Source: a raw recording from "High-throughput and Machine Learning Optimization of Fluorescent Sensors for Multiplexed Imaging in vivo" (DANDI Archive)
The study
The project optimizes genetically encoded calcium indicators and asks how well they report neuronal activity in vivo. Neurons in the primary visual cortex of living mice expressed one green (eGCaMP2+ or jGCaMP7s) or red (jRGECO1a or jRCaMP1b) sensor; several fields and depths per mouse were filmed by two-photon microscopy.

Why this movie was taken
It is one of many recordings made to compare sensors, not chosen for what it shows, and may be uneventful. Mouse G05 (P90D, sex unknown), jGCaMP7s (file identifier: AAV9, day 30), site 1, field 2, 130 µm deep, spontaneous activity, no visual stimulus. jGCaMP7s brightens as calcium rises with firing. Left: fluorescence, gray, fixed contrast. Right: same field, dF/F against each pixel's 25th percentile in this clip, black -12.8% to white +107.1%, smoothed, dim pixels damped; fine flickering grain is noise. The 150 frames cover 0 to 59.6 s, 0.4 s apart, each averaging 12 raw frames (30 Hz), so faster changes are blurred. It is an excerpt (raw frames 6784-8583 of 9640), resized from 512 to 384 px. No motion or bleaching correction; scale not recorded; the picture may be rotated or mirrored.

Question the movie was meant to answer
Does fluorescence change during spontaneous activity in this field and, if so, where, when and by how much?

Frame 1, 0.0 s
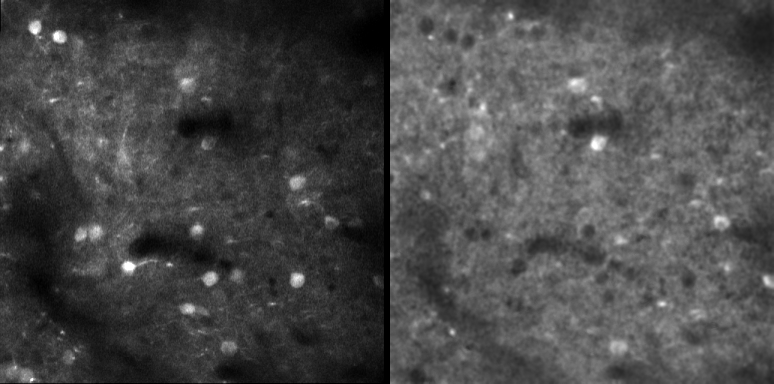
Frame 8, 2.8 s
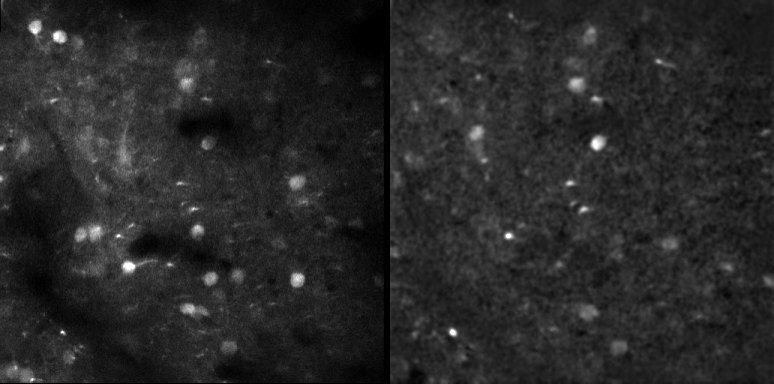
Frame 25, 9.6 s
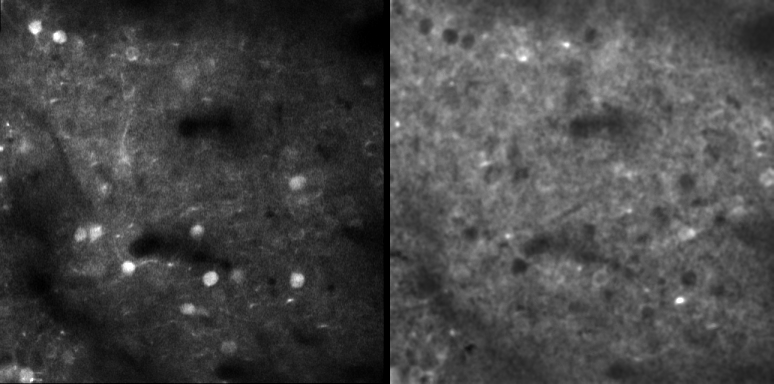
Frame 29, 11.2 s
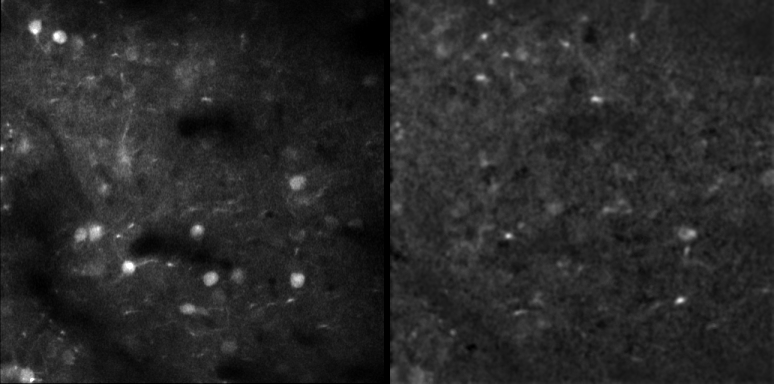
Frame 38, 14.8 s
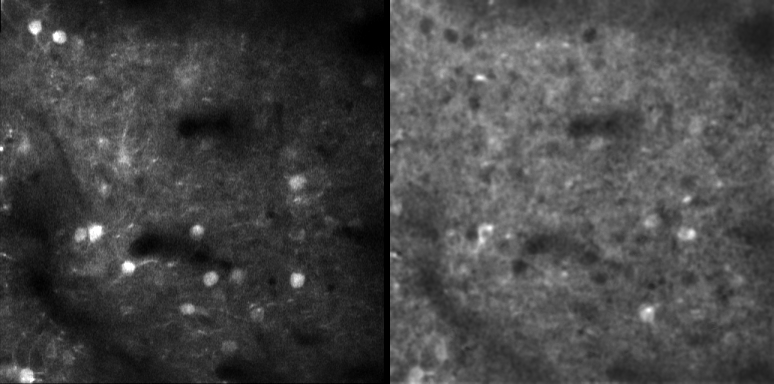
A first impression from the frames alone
Neuropil waves fall faster than expected for this slow sensor, while some single thin neurites stay bright for many seconds. Seen: field-wide signal falls from about 21% to 5% in one 0.4 s step at 58.8 s, with similar drops at 24.8 and 54.4 s, whereas the segment near the right-hand labelled soma remains bright for more than 5 s. Small compartment size alone therefore does not ensure fast decay. Established: jGCaMP7s is a slow-decaying indicator, and its unbinding limits how fast signal can fall. Inference: small, brief events may explain part of it, but so could an additive light or detector offset, haemodynamic absorption, or brief axial motion. Equal absolute gain over bright somata fits neuropil contamination and also a uniform additive offset. The dark vessels in dF/F are weak evidence against the offset because dim pixels are damped, although fibres stand out in raw fluorescence at 15.2 s, favouring real activity.

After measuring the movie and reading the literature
Small calcium signals fade faster than large ones
In one mouse's visual cortex filmed with a slow calcium sensor, the field-wide background glow faded within about half a second to a second while large signals in single fibres took 2-4 seconds, and at the same spots large signals usually faded more slowly than small ones, which may explain the difference.

Three tests this needs cannot be run: the 30 Hz data, an inert-fluorophore or z control, and spike recording. Sensor and animal are confounded, one mouse each. Motion also covaries with the falls (r 0.53-0.58), and four of six somata look 1-2% smaller at falls, so some motion contribution remains possible.

What is seen is sturdy. The whole field of neuropil drops from 23.6 to 5.7% in one 0.4 s step at 58.8 s, with like steps at 54.4 and 24.8 s; all 34 tiles fell at all six falls inspected. Its median half-decay is 0.64 s, against 1.87 s for 120 compact structures, and one neurite took 4 s. The dark corner stays flat and vessels move in proportion to local light, against an added offset. Three somata free of display clipping fall like their rings, not three to four times more as gain or blood absorption would require.

The contrast is significant in two of three jGCaMP7s movies; in the third only 15 of 27 neuropil peaks beat the compact median. In three eGCaMP2+ movies compact structures are as fast as the neuropil or faster.

The puzzle assumed one decay time. In all three jGCaMP7s movies larger events decay more slowly (rho 0.53-0.57), also among quick-rising events without rebound (0.63-0.66). At the same spot the larger event was slower in 503 of 607 spots, but in only 52 of 103 in one eGCaMP2+ movie. Noise explains part: shrunken large events gave about 2 s, real small ones 0.7-1.05 s. Against this reading, the amplitude effect after removing signal-to-noise is significant in one movie of three, small same-spot events may hold leftover neuropil, and in the main movie neuropil is still faster than small compact events (0.64 vs 0.97 s, p=0.045).

Inferred, not tested: neuropil sums many small, brief events, and bright neurites are large or prolonged ones. Sensor use-dependence, calcium buffering and continued firing are not separated; large events stay slow even as they dim. Averaging over 0.4 s hides spike trains and floors eGCaMP2+ near 0.3 s, so its null is limited; the excerpt could not create the falls. Resting light is unknown: the fastest steps still exclude 1.8 s in two of three movies.

The record reports nothing. Nearest is use-dependent slowing in boutons, PMC12045362, then faster neuropil than soma, PMC6338468. What is left is an in vivo jGCaMP7s case: a caution against one fixed decay constant, of modest interest.

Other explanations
Prolonged or repeated firing/plateaus in large events, with fixed kinetics: quick-rise, no-rebound selection leaves the effect, but 0.4 s bins hide continuing spikes; about 20%. Needs electrophysiology; cannot be run.
Thin-process geometry: could speed neuropil, and main neuropil is faster than small compact events in 1 of 3 movies; does not explain slow thin neurites; about 10% as main cause.
Axial or other motion: covaries with the falls, so a contribution cannot be ruled out; 34/34 tiles falling alike and three unclipped somata steady within 1% make it unlikely to be the main cause; about 4%. Animal movement accompanying real activity would give the same covariation. A z-stack or inert fluorophore is needed.
Laser/detector gain or haemodynamic absorption: 3 of 3 unclipped somata fall about a quarter to a third of what it predicts; about 1%.
Additive offset: corner flat, vessels proportional; below 1%, although the corner is clipped at 315 raw.
Baseline choice: if all light above apparent detector zero were signal, the fastest falls allow half-decays up to 1.35, 1.92 and 1.52 s; this excludes the 1.8 s compact median in 2 of 3 movies, not other3.

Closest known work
Nearest: PMC12045362 (opened, passages): GCaMP6f, jGCaMP7f and jGCaMP8f decay more slowly after ten spikes than one in single boutons (jGCaMP7f 77 to 126 ms). Same: decay lengthens with event size. Differs: slice, faster sensors, known spikes, no neuropil. 
PMC6338468 (opened, passages): GCaMP6s striatal neuropil decays faster than somata (2.32 vs 4.35 s), ascribed to surface-to-volume ratio. Same: neuropil faster. Differs: cholinergic cells, microendoscope, no slow thin neurites, no fast-sensor comparison.
PMC5519560 (opened, passages): correlated V1 neuropil, contamination about 0.6. PMC10060165 (opened, passages): transients are fast in small structures. PMC6664352 (opened, passages): bouton and dendrite calcium decays of 60-70 ms. PMC10441480 (opened, passages): in vitro comparison of these sensors. Dana 2019 (jGCaMP7) did not appear in searches and was not read.
Left as new: only the in vivo jGCaMP7s case, same-spot large-versus-small comparison, and its absence in one eGCaMP2+ movie.

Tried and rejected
Fine pattern of falls: maps correlate 0.03 between events, mostly shot noise. Partial correlation on SNR indecisive. Soma width with a large window shrank up to 4.2% at falls, threshold confounded by neuropil; the ring-corrected tighter window still shrank 1.2-2.1% in four somata, reported as evidence against. First registration attempt failed, redone in a check. Raw excerpting: the 59.6 s clip cannot invent a step but limits event numbers and sets baselines; 12-frame averaging blurs steps (true falls are as fast or faster), hides spike trains and puts a floor near 0.3 s on eGCaMP2+ half-decays, so some amplitude effect there could be hidden below the floor; 384 px resizing and 8-bit clipping affect bright somata, not neuropil; single optical plane leaves z motion unmeasured. 30 Hz check and inert-fluorophore control cannot be run here.

